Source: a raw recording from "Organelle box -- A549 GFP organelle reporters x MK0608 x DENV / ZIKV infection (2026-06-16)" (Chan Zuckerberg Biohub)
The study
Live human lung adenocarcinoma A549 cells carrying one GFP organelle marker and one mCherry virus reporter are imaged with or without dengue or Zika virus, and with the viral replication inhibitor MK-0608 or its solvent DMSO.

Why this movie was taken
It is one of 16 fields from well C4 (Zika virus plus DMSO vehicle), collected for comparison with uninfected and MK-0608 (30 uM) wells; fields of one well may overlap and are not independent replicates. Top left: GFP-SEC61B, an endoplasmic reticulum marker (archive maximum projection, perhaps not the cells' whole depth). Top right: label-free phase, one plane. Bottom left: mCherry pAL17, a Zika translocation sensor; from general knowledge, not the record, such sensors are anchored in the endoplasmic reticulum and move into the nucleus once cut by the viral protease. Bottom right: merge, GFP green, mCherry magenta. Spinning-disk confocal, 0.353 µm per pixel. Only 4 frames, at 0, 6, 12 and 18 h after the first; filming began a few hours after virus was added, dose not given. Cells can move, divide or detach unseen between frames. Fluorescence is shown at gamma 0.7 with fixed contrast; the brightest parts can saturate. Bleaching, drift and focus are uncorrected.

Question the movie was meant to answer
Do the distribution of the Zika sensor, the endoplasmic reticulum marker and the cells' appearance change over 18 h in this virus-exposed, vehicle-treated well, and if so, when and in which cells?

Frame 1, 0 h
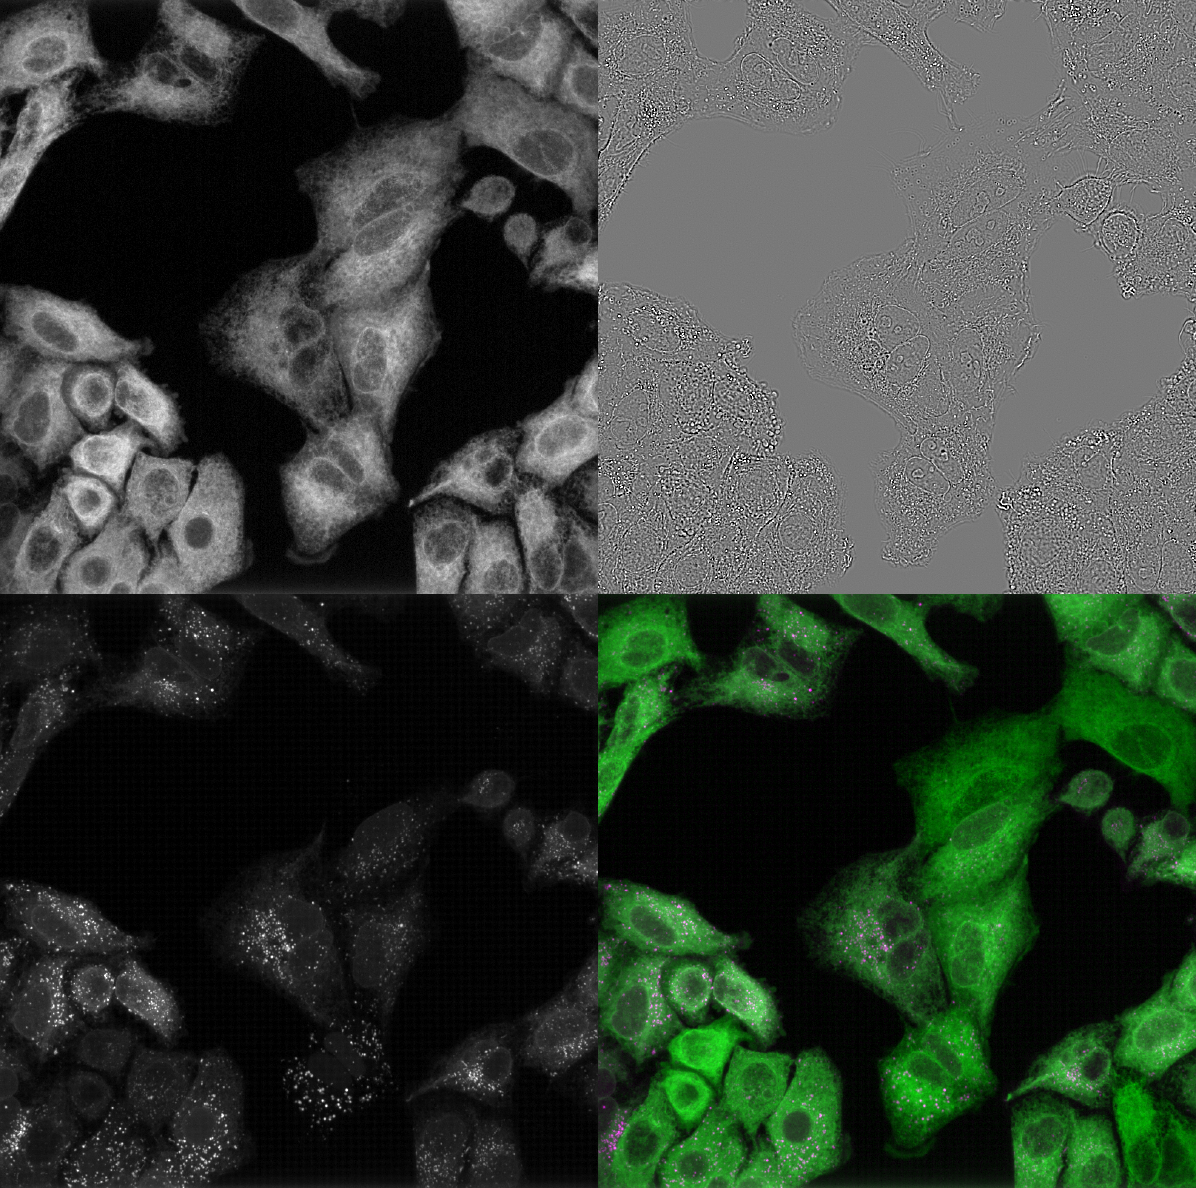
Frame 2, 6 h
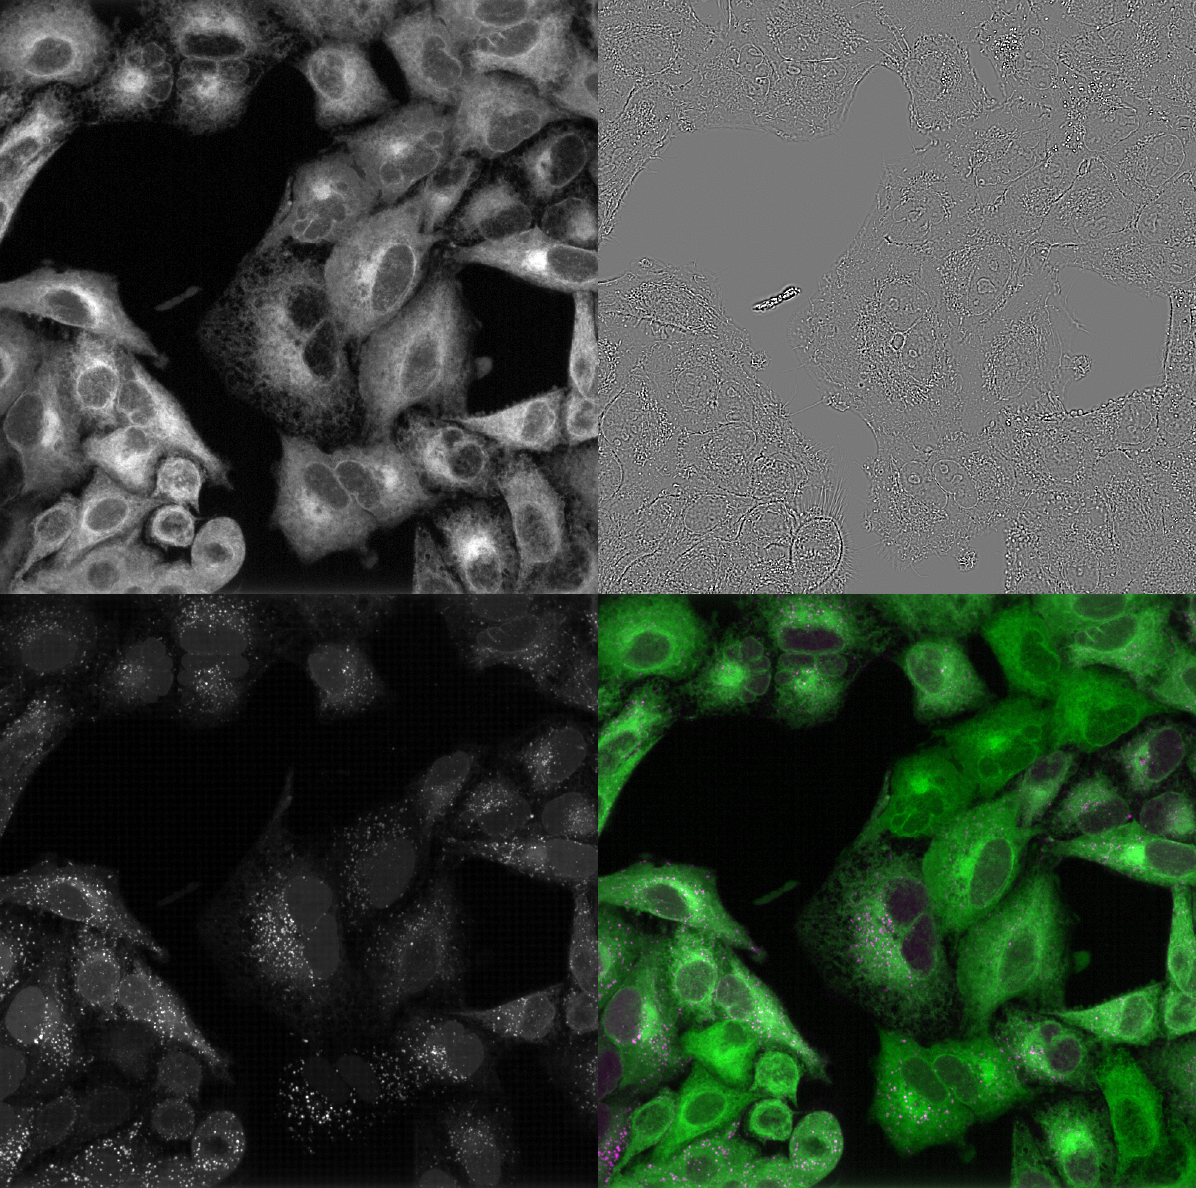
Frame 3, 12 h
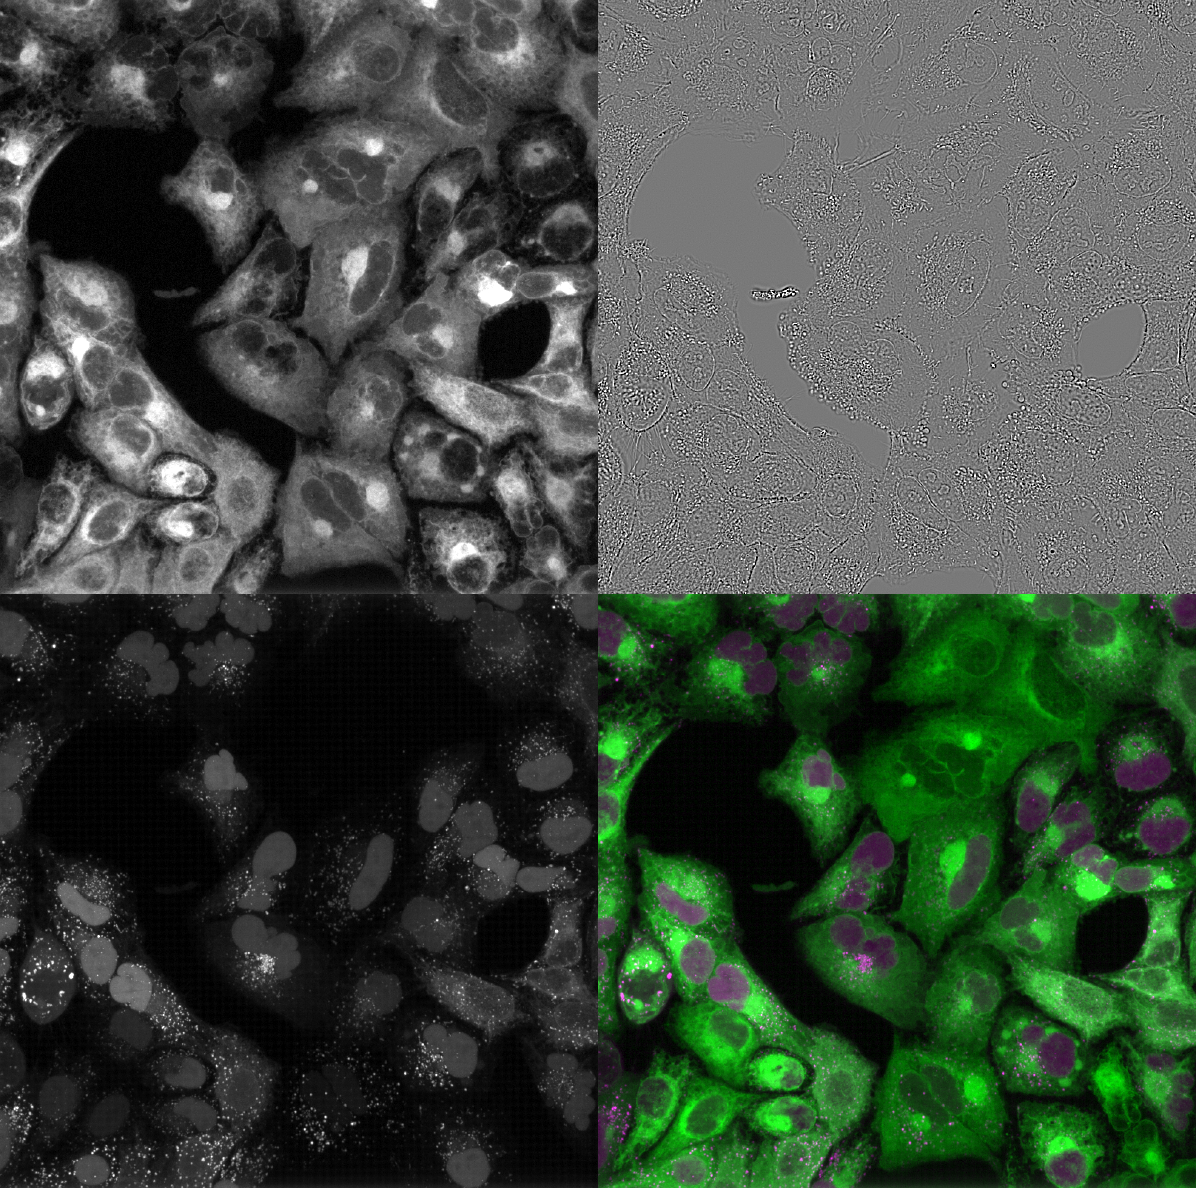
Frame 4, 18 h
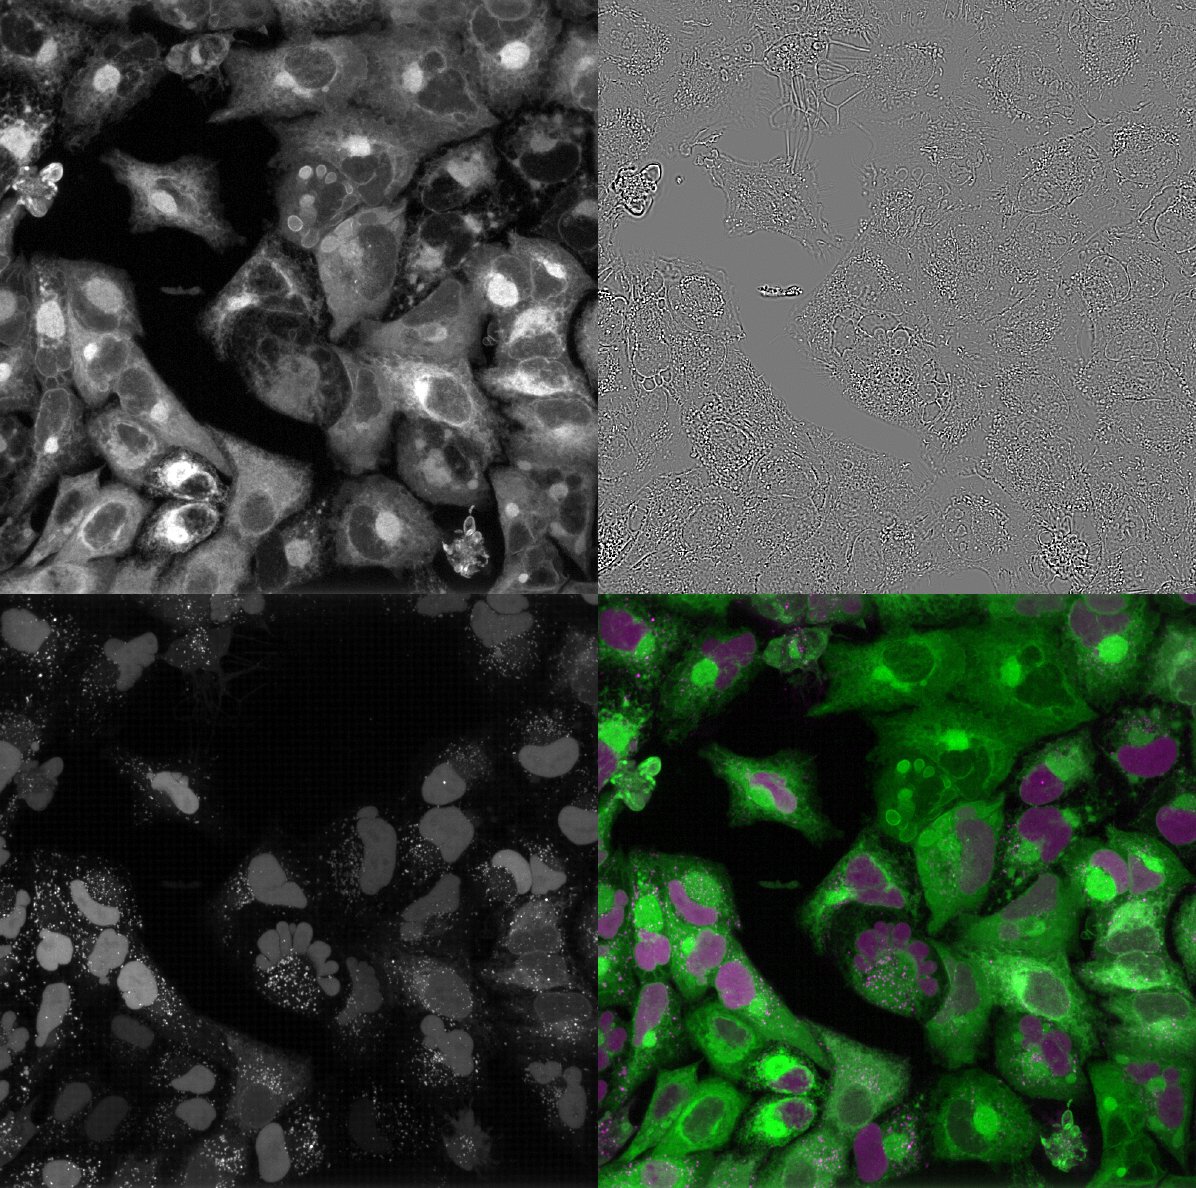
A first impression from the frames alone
A binucleate cell's nuclei appear to become an arc of many lobes around the sensor puncta. The cell has two smooth nuclei at 0 and 6 h. At 12 h the likely same cell has a few lobes around a tight cluster of puncta, and at 18 h an arc of many rounded, sensor-filled lobes surrounds a core of puncta. The lobes keep sensor well above the cytoplasm, so each seems to have an intact nuclear barrier. Two mechanisms fit. Infected cytoplasm and microtubules around the centrosome could push or pull the interphase nucleus into a rosette. Alternatively, the binucleate cell, which probably has extra centrosomes, could have failed a mitosis in the unseen 6 h and rebuilt one envelope around scattered chromosome groups. Gradual lobing already visible at 12 h slightly favours the first. Lobed nuclei also occur in uninfected A549 cells, and identity from 6 to 12 h is uncertain.

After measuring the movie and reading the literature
Petal-shaped nuclei also occur without Zika virus
In one Zika-exposed cell the nucleus is an arc of about eight petals around a core rich in endoplasmic reticulum, but two uninfected cells of the same line already show fuller flower-shaped nuclei, so the shape by itself does not require infection; whether infection makes it commoner was not measured.

Two tests this finding needs could not be completed: the rate of rosettes with and without virus (segmentation failed), and continuous tracking from 6 to 12 h. What follows rests on one cell and on two uninfected counterexamples.

The object is real. A large cell with two smooth nuclei at 0 and 6 h is followed at 12 h by a cell with a few lobes around tight puncta, and at 18 h by an arc of about eight sensor-filled petals around an ER-rich core. The 18 h body has the lowest solidity of 27 segmented in that frame, 0.68 against a median of 0.90, and sensor about eleven times that of adjacent cytoplasm.

The 6 to 12 h link is weak. Two irregular-nucleus cells stand where one stood. Their hand-outlined GFP sums to 95% of the earlier cell's while field GFP is steady, suggesting division; their nuclear areas, 729 against 396 µm², suggest an undivided cell plus a newcomer. The reader's preference for gradual interphase lobing is therefore untested.

The key control is the uninfected well. Two cells in one of two uninfected fields already show, at 0 h, rosettes of about ten or more ER-rimmed petals around a dense ER core with sensor puncta. The other field has only few-lobed nuclei. Lobed nuclei also appear in both further infected fields and in the drug-treated one. So the shape does not require virus. But the uninfected rosettes are closed rings with brighter cores, did not persist, and no uninfected cell was followed from smooth to lobed. Infection could still raise the rate or deepen lobes.

Could projection have made it? GFP is a maximum projection, and overlapping lobes or height differences can merge or hide bridges, so petals may be one connected nucleus or several. It would not create petals seen in both GFP rims and sensor fill; saturation is negligible. Six-hour sampling, not projection, is the main limit, since it hides any mitosis.

Nearest print is the centrosome-organised Zika viroplasm with bean-shaped nuclei (PMC8699624). Microtubule-deformed nuclei after mitotic slippage, though not after cytokinesis failure, are also known (PMC13672370), and Zika disturbs mitosis in neural progenitors (PMC5180086). Zika ER movement can be nocodazole-insensitive (PMC10754076). No paper accompanies the record.

I favour virus-independent lobing, perhaps accentuated by the viral ER compartment, at about 60%. Cause, microtubules and centrosome are inference.

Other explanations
1. Zika's ER compartment indents an interphase nucleus into lobes (about 25% as main cause; plausible as an addition). For: ER core compacts and sensor becomes nuclear over the same frames; arc sits on one side of the core; several multi-petal nuclei in C_4_11 at 12-18 h; compact viroplasm with bean-shaped nuclei is published. Against: 2 uninfected rosettes; published distortion is one concavity.
2. Abnormal or failed mitosis between 6 and 12 h. This concerns history and can overlap with the best explanation or rival 1 (about 45% that some mitosis intervened). For: two cells at 12 h carry 95% of the earlier cell's GFP, field GFP steady. Against: nuclear area almost doubles if both are daughters; outlines are by hand; lobes sharpen again from 12 to 18 h. No condensed chromosomes seen, but 6 h gaps would miss them.
3. Apoptotic fragmentation (about 5%). Against: uniform sensor in lobes and spread cell at 18 h, unlike blebbed dead cells in the frame. Fate after 18 h is unknown.
4. Projection or display artefact making the lobes (<3%). See full report.
5. Mistaken identity at 6-12 h (about 30%): the upper 12 h cell, or neither, is the successor.

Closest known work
NEAREST: PMC8699624 (opened by passages): Zika viroplasm beside the nucleus, organised by centrosome and microtubules, with the nucleus typically 'bean-like' concave next to it. Same: perinuclear ER core and deformed nucleus. Differs: one concavity; figure passages read are SNB19 cells; no multi-petal nuclei in passages read.
PMC13672370 (opened by passages): mitotic slippage gives RPE-1 cells, and megakaryocytes have, strongly deformed nuclei, relieved by nocodazole; tetraploid cells from cytokinesis failure keep regular nuclei. Same: multilobed nuclei. Differs: not A549, no virus; argues against binucleation alone as cause.
PMC5180086 (opened by passages): Zika raises multipolar mitoses, supernumerary centrosomes and micronuclei in neural progenitors; no rosettes in passages read.
PMC10754076 (opened by passages): live imaging of Zika ER concentration near the nucleus, movement insensitive to nocodazole, which speaks against a simple microtubule-pulled compartment; no lobed nuclei in passages read.
PMC10766649 (opened by passages): SUN2 in flavivirus replication, A549 used; passages read do not report lobed nuclei.
PMC516025 and PMC4350100 (openings only): cytoskeletal influences on nuclear lobulation.
WHAT IS LEFT AS NEW: only a multi-petal example, filmed at 6 h steps in one Zika-exposed A549 cell. An infection-specific effect is not shown.

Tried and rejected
Automatic lobe count by distance-transform peaks found 4 peaks in a body with about 8 visible lobes, so lobe counts are by eye and unblinded. Automatic segmentation at 6 h swallowed the puncta (933 µm²); hand ellipses were used, so 6 h and 12 h areas come from different methods. Nuclear solidity across wells gave no usable rate: neighbouring nuclei merge and uninfected nuclei lack contrast, so no uninfected field was measured. For what it is worth, the fraction of bodies below 0.85 in the drug-treated field at 18 h (0.39) was no lower than in infected fields (0.26, 0.39, 0.34). C_4_1 could not be opened, limit reached. Integrated nuclear sensor was not used for lineage because cleavage changes it.

